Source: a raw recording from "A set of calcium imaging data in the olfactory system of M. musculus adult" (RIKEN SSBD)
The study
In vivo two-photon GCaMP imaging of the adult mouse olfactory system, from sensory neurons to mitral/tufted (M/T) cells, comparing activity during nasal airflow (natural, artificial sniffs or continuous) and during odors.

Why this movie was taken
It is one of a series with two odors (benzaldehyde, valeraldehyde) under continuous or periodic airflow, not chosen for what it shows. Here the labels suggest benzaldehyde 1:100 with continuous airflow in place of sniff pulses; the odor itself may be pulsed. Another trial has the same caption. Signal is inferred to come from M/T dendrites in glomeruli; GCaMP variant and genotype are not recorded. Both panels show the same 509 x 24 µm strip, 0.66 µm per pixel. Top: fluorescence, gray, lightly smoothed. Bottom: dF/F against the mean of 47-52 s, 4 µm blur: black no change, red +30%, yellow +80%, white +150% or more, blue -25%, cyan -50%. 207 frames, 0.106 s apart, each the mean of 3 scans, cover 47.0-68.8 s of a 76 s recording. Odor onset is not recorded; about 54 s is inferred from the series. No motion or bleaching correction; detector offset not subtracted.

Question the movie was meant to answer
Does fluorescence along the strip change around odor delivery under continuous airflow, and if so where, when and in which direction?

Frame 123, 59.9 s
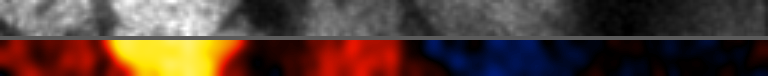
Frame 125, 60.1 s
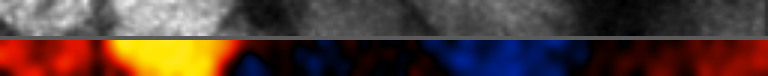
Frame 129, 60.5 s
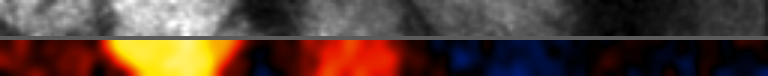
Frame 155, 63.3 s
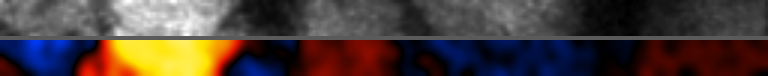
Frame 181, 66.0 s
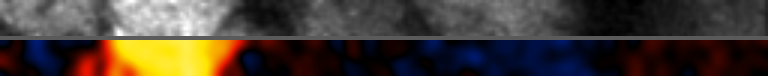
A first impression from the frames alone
An excited glomerulus undershoots its resting calcium for about five seconds after the bursts stop. Seen: during the rhythm the far-left tuft's troughs stay about 10-15% above baseline, but after its last burst it passes through baseline near 60.8 s, averages about -13% (near -20% in the core) at 61.5-62.5 s and recovers to about -2% by 66.0 s. An indicator's decay cannot take it below rest. The notes report the same decrease in three benzaldehyde trials and its absence in three valeraldehyde trials that do not excite this tuft. Established: sensory neurons can respond to airflow itself, and they adapt to odor. Inference: steady airflow may keep this glomerulus tonically active at rest, and benzaldehyde may temporarily desensitize the same axons' response to flow. Lateral inhibition is the alternative, but the second tuft stays active while the undershoot lifts. The texture of this tuft changes at the same time, so the size of the decrease is uncertain.

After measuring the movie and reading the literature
Two odor-driven glomeruli dip below rest after odor
After an odor stops, a spot of olfactory-bulb output dendrites that the odor had excited falls roughly 13-24% below its resting calcium signal for several seconds (3 of 3 trials), and a second spot does the same for another odor (3 of 3), but other excited spots in the same field do not.

The deciding tests are absent: no sensory-axon imaging, no stopped-flow trial and no reference dye. The observation is confirmed; the proposed cause cannot be decided.

After benzaldehyde the far-left glomerulus does not simply return to rest. In the main movie it crosses baseline at 60.75 s, reaches -24% at 62.4 s and regains -3% at 67.7 s. The decoded colour panel gives -14.8%, against -0.9% for the worst baseline window. The dip occurs in 3 of 3 benzaldehyde trials and 0 of 3 valeraldehyde trials; tuft 4 dips to -37 to -43% in 3 of 3 valeraldehyde trials. Translation correction leaves it unchanged.

It is not a rule for excited glomeruli. Tuft 2 was excited in six of six trials and the right region rose early in six of six; neither dipped. Tuft 4 is also 12-17% below rest after benzaldehyde, though excited early in one of those three trials, which may be lateral inhibition.

The reader proposed lost airflow drive. The two periodic trials test part of this. Phase of the air-locked rhythm near-reverses in 3 of 6 driven tuft-trials and 0 of 4 weakly or undriven ones, surviving registration and present in all four quadrants of the left core and tuft 4. But tuft 2 reverses while far above rest, tuft 4 after benzaldehyde dips without reversing, and tuft 3 after benzaldehyde shifts transiently by 58 degrees. With one periodic trial per odor, the reversal is a lead. I put adapted axonal drive at 40% and local post-excitatory inhibition at 40%.

Could processing have made this? Averaging three scans leaves about 5.7 samples per air cycle, enough for 1.67 Hz; faster heartbeat signals could alias, but the right region keeps its phase to within 10 degrees under the same sampling. A monotonic gamma cannot reverse phase. Black-level and offset treatment changes the percentages, so the exact depth is uncertain. The single-plane, 24 um strip cannot exclude axial movement or show whole glomeruli. The excerpt ends at 68.8 of 76 s, so full recovery is not seen.

The record has no paper, and the probable source was not reachable; its figures may show these traces. Nearest opened is PMC4585128, peripheral habituation after long odor. PMC13116878 shows airflow-dependent basal activity, and PMC8578712 suppression during odor. The dip is a new case of a known kind; no passage read reports the odor-dependent phase reversal.

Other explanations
1. Post-excitatory inhibition or afterhyperpolarization within the glomerular circuit: about 40%, equal to the leading account. For: seconds-long, odor-specific, can re-time the air response. Against: 0 of 6 dips in tuft 2; no direct test. PMC8578712 concerns suppression during odor, so it does not decide.

2. Lateral inhibition: about 8% as main cause in the left tuft. Against: tuft 2 is nearly constant (+132 to +125% in the main movie, +118 to +116% in trial 10) while the left core recovers (-23 to -5%, -13 to +1%). For: it would fit tuft 4 after benzaldehyde, -12 to -17%, sustained and in 2 of 3 trials without excitation (call 38A).

3. Hemodynamic dimming, acidification, indicator photophysics: about 7%. For: no reference channel. Against: phase reversal, and tuft 2 does not dip.

4. Motion or focus: about 3%. Against; odor specificity; air-locked frame shifts are at most 0.02 px in trial 11, but up to 0.18 px in trial 15 (call 38B). Axial focus untested.

5. Spill-over from tuft 2: biases the left tuft's right edge upward; may supply some antiphase residue, although the quadrants farthest from it also reverse (call 38B).

Remainder: other or mixed.

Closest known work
Nearest opened: PMC4585128, M/T-side GCaMP2 in anesthetized mice: 30 s odor reduces later odor responses for minutes, attributed to peripheral adaptation. Same: history-dependent loss in odor-exposed glomeruli. Differs: responses to test odors, not resting level or air-locked phase; minutes, not seconds.

PMC13116878 (opened): basal glomerular calcium depends on sensory-neuron firing and airflow; no post-odor dip in the passages read.
PMC8578712 (opened): M/T GCaMP6f decreases during odor, presumed inhibition of ongoing spiking; not after odor.
PMC6597857 (opened): inhalation-linked suppression, also to clean air; no reversal after odor in passages read.
PMC3610170 (opened): sniff-locked M/T glomerular signals; no undershoot in passages read.
PMC6397952 (opened): M/T responses to concentration decrements; spikes, within a sniff.
PMC8474650, PMC5719977, PMC8127944, PMC8369031, PMC4219419, PMC5615249, PMC7335155: opened by key terms only; no match found.

Post-excitatory inhibition of mitral cells is recalled as established, not checked in a specific paper. Left as new: the paired odor-specific dips in neighbouring glomeruli as an example, and the post-odor reversal of air phase in 3 of 6 driven tuft-trials.

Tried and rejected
General rule "excited glomeruli undershoot": rejected (tuft 2 in 0 of 6, right region in 0 of 6; call 38A). "Reversal marks driven glomeruli": narrowed to 3 of 6 (call 38B). Registration does not remove the dip or the reversal. Lateral inhibition by tuft 2: time course mismatched in the left tuft. Exponential recovery fit: poorly constrained. Reduced spontaneous fluctuation in the left core: not clear (main movie 2.8-5.4% before, 2.2-3.5% during the dip; trial 10 1.7-3.0% before, 1.7-2.5%); clearer in tuft 4 after valeraldehyde (2.2-2.5% to 1.0-1.3%). Odor map versus undershoot map in the left tuft: r -0.28 to -0.47; its undershoot maps also correlate with continuous valeraldehyde ones (0.36-0.81), so fine texture is not evidence. Dose ordering (odor 23.7, 28.7, 33.6; dip -5.2, -12.1, -13.5) fits, but n = 3.

